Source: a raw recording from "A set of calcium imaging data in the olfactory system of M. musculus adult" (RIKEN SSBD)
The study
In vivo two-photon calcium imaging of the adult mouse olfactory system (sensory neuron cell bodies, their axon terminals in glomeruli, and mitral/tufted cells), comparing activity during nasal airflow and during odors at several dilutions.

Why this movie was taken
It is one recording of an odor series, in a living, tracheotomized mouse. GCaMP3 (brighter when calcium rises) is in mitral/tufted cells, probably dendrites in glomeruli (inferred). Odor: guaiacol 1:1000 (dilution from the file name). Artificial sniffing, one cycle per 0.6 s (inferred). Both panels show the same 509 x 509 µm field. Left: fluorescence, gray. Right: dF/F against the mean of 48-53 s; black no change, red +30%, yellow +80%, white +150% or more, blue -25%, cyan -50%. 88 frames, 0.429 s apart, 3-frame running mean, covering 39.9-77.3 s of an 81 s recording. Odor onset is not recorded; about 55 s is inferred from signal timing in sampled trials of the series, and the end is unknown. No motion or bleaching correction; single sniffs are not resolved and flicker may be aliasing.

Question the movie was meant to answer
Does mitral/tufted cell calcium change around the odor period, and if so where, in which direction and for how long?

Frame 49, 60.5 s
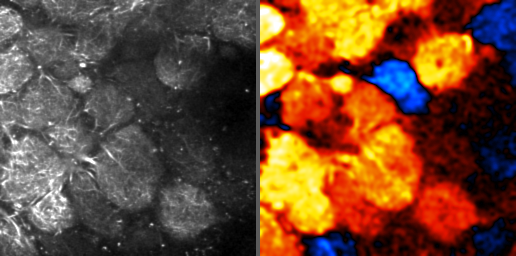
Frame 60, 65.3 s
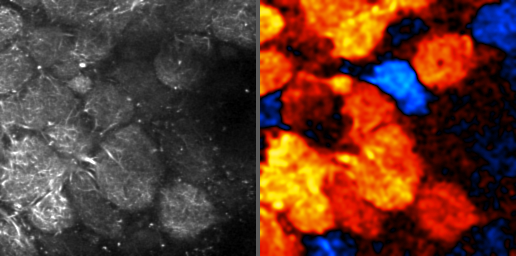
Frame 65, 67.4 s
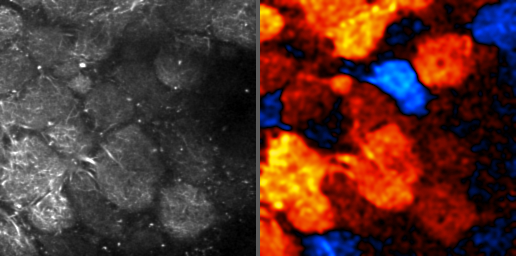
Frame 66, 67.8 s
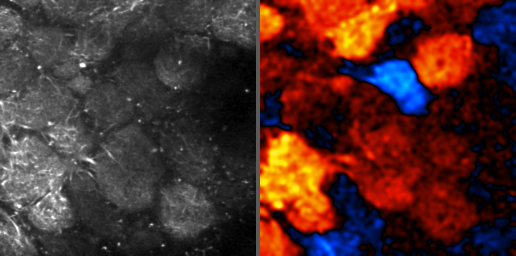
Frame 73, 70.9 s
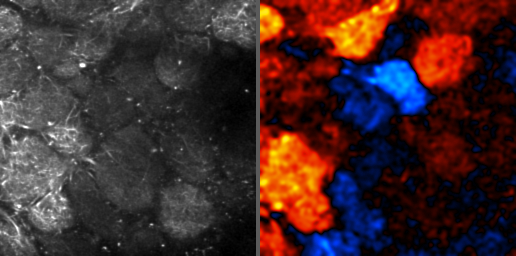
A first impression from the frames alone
A central glomerulus goes from weak excitation to a flat, deep suppression that outlasts the probable odor end and loses its sniff flicker. Seen: calcium rises to about +35%, crosses reference near 57.9 s and stays near -35% from about 60.5 s to 77.3 s. Its branches, clear at rest, nearly vanish in raw fluorescence. The corner glomerulus is also suppressed but is back at reference by 68.7 s. My notes record similar lasting suppression in two other trials. Inference: a constant level with no flicker suggests a floor, where tonic airflow-driven activity has been silenced and about a third of resting fluorescence was activity-dependent. The persistence could come from sensory-neuron depolarization block or OR-specific odor antagonism, long GABA-B or peptide-mediated inhibition, or a lasting change in tuft excitability. Suppression during odors is known; an unchanging plateau about 9 s beyond the fast loss in neighbours is less expected.

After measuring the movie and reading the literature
An odor flips one glomerulus to lasting near-silence
In all three trials recorded from one mouse, about 12 seconds of a smoky odor first excited and then pushed down one spot in the smell-processing part of the brain, removing its detectable sniff-by-sniff signal for about 9 seconds after nearby spots showed that the odor had ended.

The decisive tests could not be run: no movie of this field stops the airflow, gives a blank odor or images sensory terminals. What follows is one glomerulus in one mouse, over three trials.

Mitral and tufted cell dendrites at rest here follow the sniff cycle. At this slow frame rate it appears as a 0.67 Hz flicker whose phase follows the scan rows, as an alias should. The question was whether one bright central glomerulus loses this activity after guaiacol and fails to regain it when odor ends.

In 3 of 3 trials it does. In the main movie it rises 47%, drops below rest at 57.9 s and is on its plateau by 60.5 s, about -35% by the color panel and -43% by the gray one. Its flicker falls from 2.6% to below 0.5%. When the large neighbor switches off at 67.8 s it moves by less than 2%. In frames 86-87 it begins to rise, in all three trials, so the silence is not permanent.

Drift, focus and noise do not explain this. The running mean weakens flicker equally before and after.

Is the plateau a floor? Resting brightness varies by 13% between trials, the late plateau by 4%. A bottom-edge glomerulus shows 15% and 4%; it is suppressed in two trials, and in the third it already rested at that level without sniff flicker. Two unsuppressed glomeruli follow their resting level, as expected. This favors a floor, but with three points, and two other neighbors whose rest barely varied also gave slopes below one. GCaMP3 may also be blind to weak residual activity.

Other results count against a simple story. Pre-odor flicker does not predict which places are suppressed. The corner glomerulus rebounds in only two of three trials. Two neighbors that stay excited through the odor dip 6-16% below rest afterwards, so some post-excitation undershoot is common here.

The cause is untested. Loss of sensory drive is my first choice: excitation precedes, sniff coupling goes, and suppressed mitral/tufted calcium elsewhere nearly always accompanies reduced glutamate (PMC8059884). Lasting inhibition remains possible. One rat study found spontaneous bulb spiking unaltered when the nerve was blocked (PMC3166066), which cautions against this choice.

Biphasic, suppressive and post-odor responses and airflow-driven baselines are known. The combination of a near-constant floor entered during odor and held past its end was not found in the passages read. The source paper was not readable and its Figure S4 may show these trials.

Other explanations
1. Lateral or feedforward inhibition, about 25%. For: many neighbors are excited, some to 77 s. Against: C does not move when others switch off at 67.8 s; PMC8059884 rarely saw suppression without glutamate loss. Not excluded.

2. Inverse agonism or antagonism at the receptor, about 10%. For: would abolish tonic drive. Against: the opening +40 to +54% needs a second step. Untested.

3. Intrinsic or post-excitation shutdown of tufts, about 15%. For: two neighbors, D and lower left, also dip 6-16% below rest after odor, so some post-excitation undershoot is common here. Against: two more strongly excited ones (E, left) stay above rest.

4. Indicator floor as contributor, about 25%: activity below GCaMP3 sensitivity would look flat, so 'silent' means no detectable sniff modulation.

5. Focus, blood, bleaching, drift: under 3%. pH untested.

6. Processing. The 3-frame running mean weakens sniff flicker equally before and after, so it cannot create the loss; it blurs onset by about a second and may affect the first and last frames. A single optical plane could miss active branches elsewhere in the glomerulus. Fluorescence from out of focus could add a constant that looks like part of a floor; this was not measured. If relative flicker had persisted at the lower level it would be about 35e-4; 6e-4 was measured.

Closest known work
Nearest: PMC8059884 (passages read). Same: mitral/tufted glomeruli in anesthetized and awake mice with adapting, biphasic (3.5% of glomerulus-odor pairs in glutamate) and suppressive responses; suppression tracks lost glutamate drive. Differs: 2-4 s odors; in the passages read no plateau held far past odor end, no floor or flicker test. What is left as new is only that combination, in 1 glomerulus.

PMC13066794 (passages read). Same: glomeruli that respond to odor are suppressed after it; odor-specific activity for up to a minute. Differs: inversion at odor end, whereas C shuts off during odor.

PMC13116878 (passages read). Same: glomerulus-specific, partly airflow-driven basal activity, removed by tetrodotoxin, allowing graded decreases. Differs: other sensor, awake mice; no odor-driven fall to a floor in the passages read.

PMC4585128 (passages read). Same: minutes-long reduction after odor, attributed to sensory-neuron adaptation. Differs: tests evoked responses, not resting activity.

PMC11908152 (passages read): concentration-dependent excitation and suppression, attributed to inhibition. PMC7335155 (passages read): antagonism in sensory neurons. PMC3166066 (passages read): blocking the nerve left spontaneous bulb spiking unaltered, which counts against equating tonic activity with sensory input.

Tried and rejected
Pre-odor flicker as predictor of suppression depth across all labelled blocks: no consistent relation (rho 0.01, -0.17, -0.16 during odor; 0.03, -0.06, -0.05 after), so tonic drive alone does not predict which glomerulus is silenced. Drift, repeated frames, focus and noise: rejected. My first version said that the late rise was in two of three movies; the frame 86-87 test finds it in 3 of 3. It also gave too narrow ranges for puncta (-3 to +7%) and for branches (44-58%), corrected here. Searches for the source paper failed.

